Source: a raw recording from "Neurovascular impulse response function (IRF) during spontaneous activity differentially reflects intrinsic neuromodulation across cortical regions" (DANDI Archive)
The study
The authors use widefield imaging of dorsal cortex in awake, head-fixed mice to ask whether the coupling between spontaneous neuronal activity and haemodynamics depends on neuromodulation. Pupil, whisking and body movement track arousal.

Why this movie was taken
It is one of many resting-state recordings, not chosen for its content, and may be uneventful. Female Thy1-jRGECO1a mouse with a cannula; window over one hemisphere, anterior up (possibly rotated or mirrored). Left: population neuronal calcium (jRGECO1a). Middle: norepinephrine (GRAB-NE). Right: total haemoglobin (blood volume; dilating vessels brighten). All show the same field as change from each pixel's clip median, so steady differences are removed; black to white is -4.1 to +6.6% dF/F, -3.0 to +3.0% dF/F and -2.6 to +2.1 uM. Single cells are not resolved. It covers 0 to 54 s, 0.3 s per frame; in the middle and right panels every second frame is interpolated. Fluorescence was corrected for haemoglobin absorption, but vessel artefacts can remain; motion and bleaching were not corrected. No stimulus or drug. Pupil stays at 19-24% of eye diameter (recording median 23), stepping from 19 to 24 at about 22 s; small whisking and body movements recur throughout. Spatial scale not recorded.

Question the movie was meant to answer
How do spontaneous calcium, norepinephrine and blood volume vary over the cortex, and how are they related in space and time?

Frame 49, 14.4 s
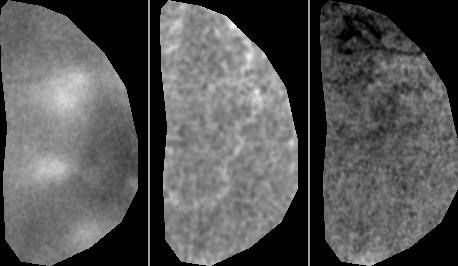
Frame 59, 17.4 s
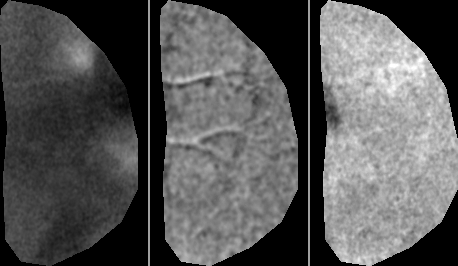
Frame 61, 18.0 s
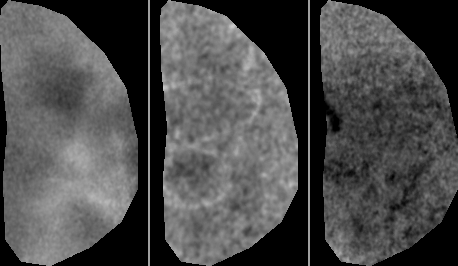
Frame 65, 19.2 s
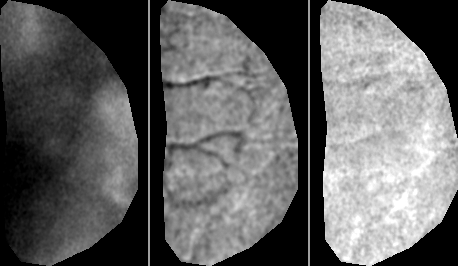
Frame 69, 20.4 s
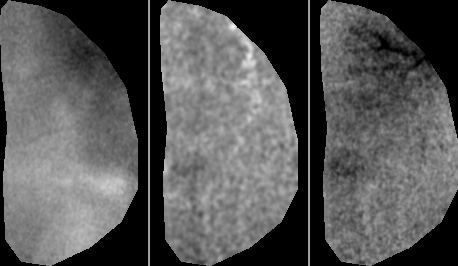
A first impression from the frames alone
Two separate cortical sites repeatedly fire together as a pair. Seen: compact calcium foci stand at nearly the same two places in the same frame at 14.4, 32.7, 36.9 and 41.4 s, and more weakly at 26.4 and 39.9 s. The tissue between them is less active each time. The notes treat the medial site and the central bursts separately and never describe the pair. Established: strongly connected cortical areas often co-activate at rest. Inference: these may be two nodes of one sensorimotor or parietal-frontal network, joined by long-range axons or a shared thalamic input. The medial site also fires alone (12.3, 30.6 s), so the coupling would be conditional.

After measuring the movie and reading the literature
Two cortical spots often light up together
In one resting mouse, two separate patches of cortex brightened together in 7 episodes where about 3.5 were expected by chance, mostly when the body was moving more than usual, but what links them was not tested.

The causal test this finding needs, silencing one site, cannot be run here; nor can atlas registration, the full recording, or movement finer than 2 s. And one test came out against a strong claim: without local referencing, the two sites share almost nothing beyond the hemisphere mean and the cortex between them (r=0.09, p=0.185). The claim kept is narrow: in one mouse, two compact calcium foci coincide more often than chance.

What is seen. One focus is central, behind the anterior transverse vessel; the other is medial and further back, 72 px away. There are 7 joint events of 13 at the first site and 14 at the second, against 3.5 expected (p=0.023). Four of the six cited moments pass; 39.9 and 41.4 s are weak. The tissue between is dimmer in all six. Relative to its own surround each site follows the other at zero lag (r=0.57; 0.52 without cited frames; 0.43 after removing mean and mid-point). A third posterior-lateral site joins, and the 'solo' event at 30.6 s lies 14 px from the medial site.

Could processing make it? Calcium frames are subsampled, not averaged or interpolated; median subtraction and 0.8-1.5 px smoothing cannot link sites 72 px apart. My ring subtraction does not create it. The 54 s excerpt and after-the-fact site choice do make the p values optimistic. Vessel motion and haemoglobin removal leave the correlation, and haemoglobin rises 0.6 s later at both sites, so neuronal activity is likely.

What drives it is untested. For movement: both sites track the accelerometer (rho 0.72, 0.59), and 6 of 7 joint events, though 4 of 6 cited ones, sit in above-median bins. Against: pairing is equal in low- and high-movement bins (0.50, 0.51), stays within bins (0.65), barely changes when movement is removed in the second recording (0.69 to 0.65), and was not triggered by the movement bout in the drug recording. Movement-linked recruitment of two connected nodes is my best reading at about even odds; intrinsic coupling is close behind.

Repeats: 1 of 2 same-mouse movies. It recurs in rec_16137816, mostly in one burst and weakly after referencing (0.20); it is absent in rec_16137834 under blockade, where drug, stillness, arousal and weaker registration are confounded. The other mouse was inconclusive.

The record does not mention it; the paper was not found. PMC10592480 already shows movement-active limb regions and behaviour-dependent correlations in this indicator line. Only this particular pair, in one animal, is new.

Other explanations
1) Coupling independent of movement, by long-range axons or shared thalamus (about 35%). For: zero lag, within-bin and low-movement correlation. Against: 6 of 7 joint events in higher-movement bins; absent in 834. Not separable from fast reafference here.
2) Shared medial-cortex activation with two local hot spots, rather than a private link (about 10%, and may coexist with either). For: unsubtracted partial on the mid-point only 0.09 (p=0.185); third site joins; other site pairs at 60-85 px reach 0.7, this one is at the 99.3rd percentile. Against: valley in 6 of 6 cited frames; local contrast 0.43 after mid-point removal.
3) Vessel shading, motion or haemoglobin artefact (about 3%). Against: valley in one frame about 35 px wide vs vessels a few px; removing vessel-edge components leaves 0.58; removing same-site haemoglobin leaves 0.45. In 816 the islands lie either side of a transverse vessel, so shading may contribute there.
4) Chance (about 2%): p=0.023 by events, stronger by correlation; sites were chosen after viewing, so these p values are optimistic.

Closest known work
Nearest opened: PMC10592480 (Shahsavarani et al.; passages read). Same: awake mice including Thy1-jRGECO1a, widefield calcium plus haemodynamics, paw regions active with locomotion, brief startle/twitch activation of broader sensory regions, correlations that change with behaviour and arousal. Differs: regional correlation matrices around locomotion, five-mouse data; the passages read do not describe this two-focus event. Left as new: only the specific pair in one mouse.
PMC5328594 (opened): attributes temporally correlated spontaneous motifs largely to intracortical axons, citing Mohajerani 2013; differs, spike-triggered maps.
PMC6814845 (opened): hindlimb, retrosplenial and parietal-association spontaneous correlations; differs, voltage dye, mostly anaesthetised, neuropathy.
PMC5438099 (opened): seed maps for HL, M1, BC, V1, RS; figures not viewable.
PMC11177117 (opened): similar imaging system; no pair in the passages read.
PMC3928052 and PMC6596702: not in the open collection; leads only.

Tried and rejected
Ring-subtraction artefact (rejected, partial on both rings 0.34, cross-terms negative). Vessel-edge motion, haemoglobin and GRAB cross-talk, and global brightening as sole cause. Lead-lag between sites: none beyond 0.3 s. Misregistration rescue of 834 by up to 15 px (best 0.28) and its movement bout as trigger: not found. Homologous pair in the other mouse: inconclusive. Not runnable: silencing, atlas registration, full recording, 10 Hz accelerometer. A check failed on an import.

